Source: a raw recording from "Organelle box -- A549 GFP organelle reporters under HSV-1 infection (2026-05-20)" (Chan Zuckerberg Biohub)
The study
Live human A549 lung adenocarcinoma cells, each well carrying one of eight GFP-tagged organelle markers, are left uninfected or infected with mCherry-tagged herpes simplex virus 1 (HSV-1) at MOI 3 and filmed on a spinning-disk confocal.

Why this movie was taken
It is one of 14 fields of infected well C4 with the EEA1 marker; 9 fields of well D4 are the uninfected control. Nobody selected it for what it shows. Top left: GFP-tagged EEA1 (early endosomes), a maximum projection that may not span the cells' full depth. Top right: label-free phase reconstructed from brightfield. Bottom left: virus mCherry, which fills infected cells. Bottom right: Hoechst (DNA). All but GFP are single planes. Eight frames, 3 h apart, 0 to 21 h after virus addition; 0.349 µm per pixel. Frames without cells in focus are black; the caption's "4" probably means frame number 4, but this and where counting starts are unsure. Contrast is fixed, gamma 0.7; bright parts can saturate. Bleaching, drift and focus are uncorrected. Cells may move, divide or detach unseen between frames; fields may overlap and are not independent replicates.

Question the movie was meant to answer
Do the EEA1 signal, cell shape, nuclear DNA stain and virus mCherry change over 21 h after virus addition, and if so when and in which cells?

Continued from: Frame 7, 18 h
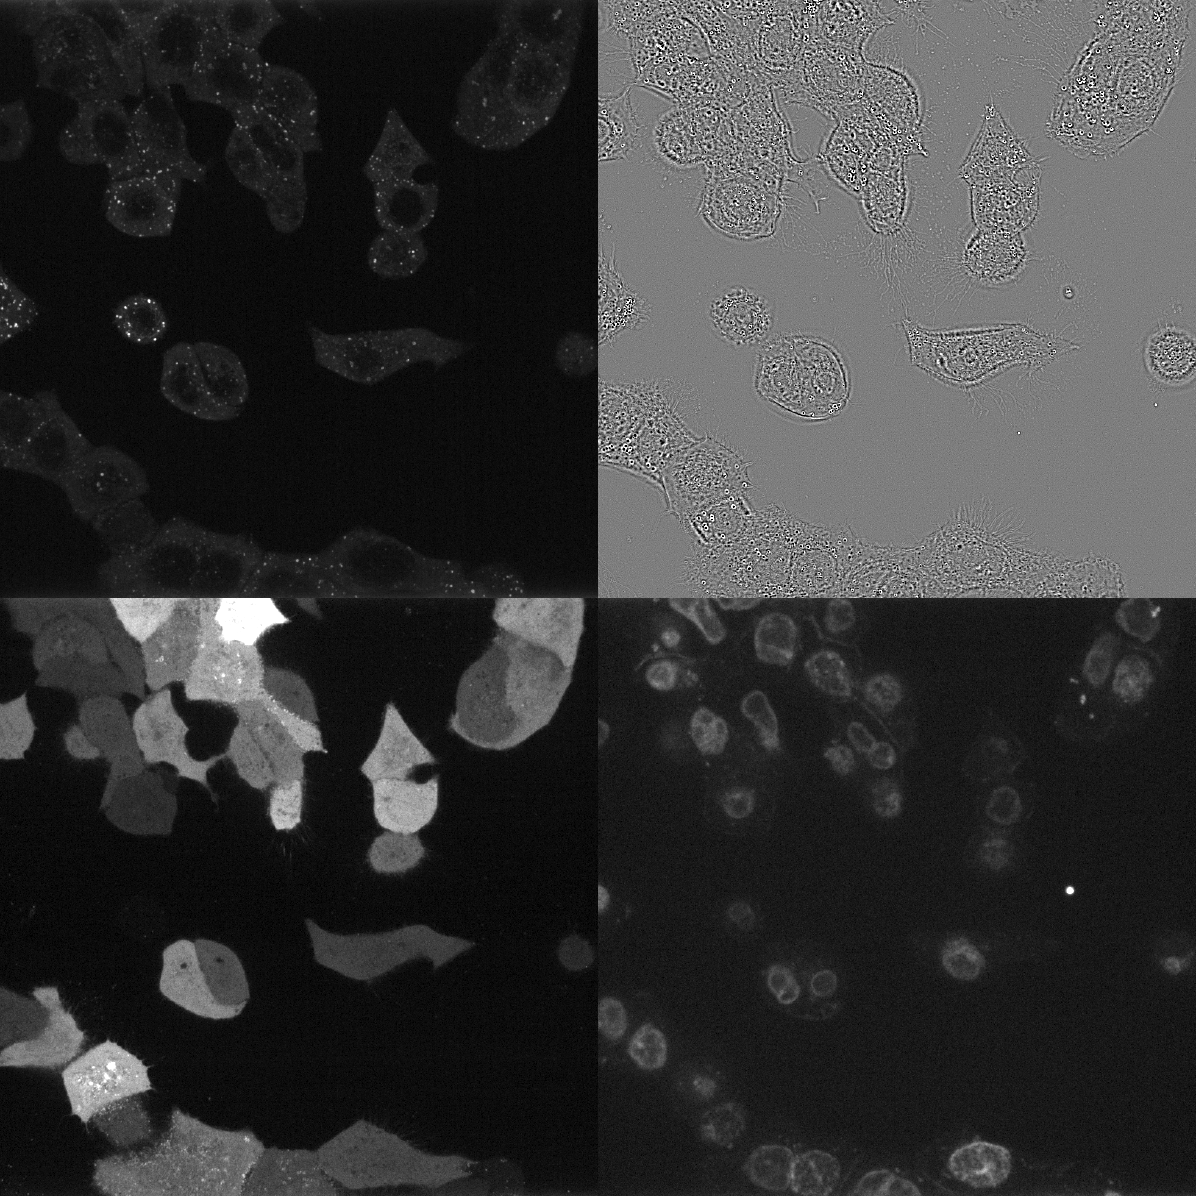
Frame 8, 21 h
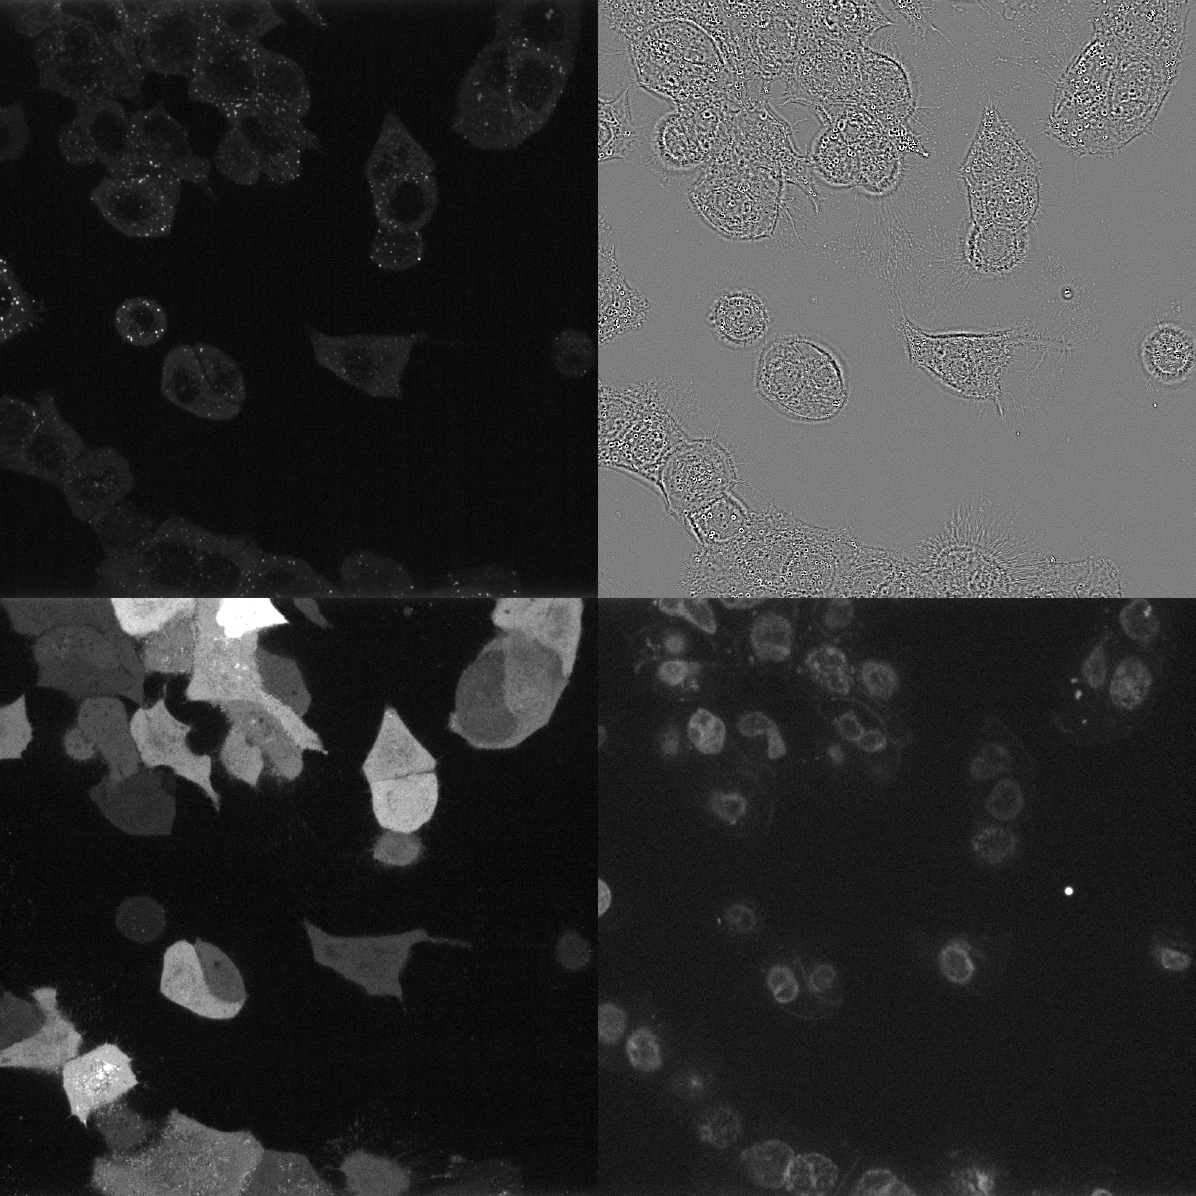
A slow cell is entering infection while adhesion keeps failing unevenly. The small rounded cell beside the compact pair now clearly has faint mCherry, confirming its suspected trace at 18 h. Its EEA1 puncta remain bright but look fewer, whereas the still mCherry-negative cell at the field edge keeps many. That ordering fits EEA1 loss following infection, though focus could contribute. In the pair, the late starter has gained about another fifth in mCherry, a smaller step than before, while its sister stays flat, so its expression is slowing but has not stopped.

The island's tip cell has been drawn up against its neighbours, leaving long retraction fibres behind. It no longer stands out by its mCherry and its nucleus is faint and blurred, so it has probably rounded up above the single focal plane, although loss of its contents cannot be excluded. The cells flanking the hole stay apart, joined at most by a thread. A spread lower-island cell has likewise collapsed into a compact body ringed by fibres. Contacts are not simply being lost, however: the notch between the trio's peaked cell and the cell below it has closed to a seam. The isolated cell's protrusion has thinned to a tail as another margin extended, so it can still reshape its edge. No tracked cell has clearly lysed by 21 h.

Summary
HSV-1 delivers its DNA to the nucleus, where viral expression and replication remodel the host cell. At 0 h these A549 cells were mostly spread in islands, with many EEA1-bearing early endosomes and textured chromatin. mCherry first appeared clearly in two cells by 3 h, spread by 6 h and reached most cells by 12 h, probably reflecting unequal viral dose, different delays before expression and perhaps secondary spread. Typical DNA stain halved by 3 h, often before mCherry, and from 6 h many mCherry-positive nuclei carried stain at the rim around a dim interior, as expected if replication compartments displace chromatin (PMC6832731). EEA1 puncta brightened by about 30% at 3 h, then were lost: the field held about 57% of its starting number at 6 h, a third at 12 h and a seventh at 21 h. Cells contracted sharply by 3–6 h; some later re-spread, while others collapsed at 18–21 h. The isolated cell kept reshaping its edge, and no tracked cell clearly lysed.

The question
Yes, all four readouts change, and three uninfected control fields do not show these changes. mCherry is absent at 0 h, clear in two cells at 3 h, in more at 6 h and in most by 12 h, with the small rounded cell clearly positive at 21 h. Cell cover falls from 55% to 35% of the field by 6 h, often before detectable mCherry; controls fill in instead. Dim-centred nuclei reach over a third by 6 h, against about a tenth or fewer in controls at that time, whose stain only fades gradually, by about 40% over 21 h. EEA1 puncta fall from 5.5 to 1.3 per 100 µm² of cell, beginning between 3 and 6 h; a second infected field falls from 4.7 to 1.5, while controls stay at 6–7. Bleaching is therefore not the main cause. An mCherry-negative edge cell keeps its puncta, yet the dim rounded cell at the opposite edge loses nearly all, so loss does not scale with mCherry level. In the compact pair haze did not rise as puncta vanished, so loss of EEA1 or of endosomes is as likely as release. Focus, one control well and unknown mock treatment limit attribution to viral genes.

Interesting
1. Contraction, brighter EEA1 puncta and nuclear dimming preceded detectable mCherry in many cells, and some cells re-spread by 12 h. Early infection below detection, viral signalling or the inoculum could explain this. The timing is secure and absent from the controls; the cause is unknown. Compare mock inoculum and UV-inactivated virus, with frequent imaging from addition.

2. In the compact pair, the late starter overtook its neighbour by 15 h and ended roughly three times brighter. Elsewhere onset time and expression level correlate but not always (PMC5671993), so genome number, cell state or antiviral responses may separate them. I am confident of the reversal, less so that they are sisters. Track divisions before infection, then count viral genomes and transcripts per cell.

3. mCherry spots in the bright lower-island cell, visible at 6 h, had clustered by 15 h, then compacted with little further growth. They do not overlap EEA1, so they are probably not early endosomes; viral protein assemblies, aggregates or lysosomal mCherry remain possible. Stain LAMP1 and viral capsid, compare an untagged virus, or use correlative electron microscopy.

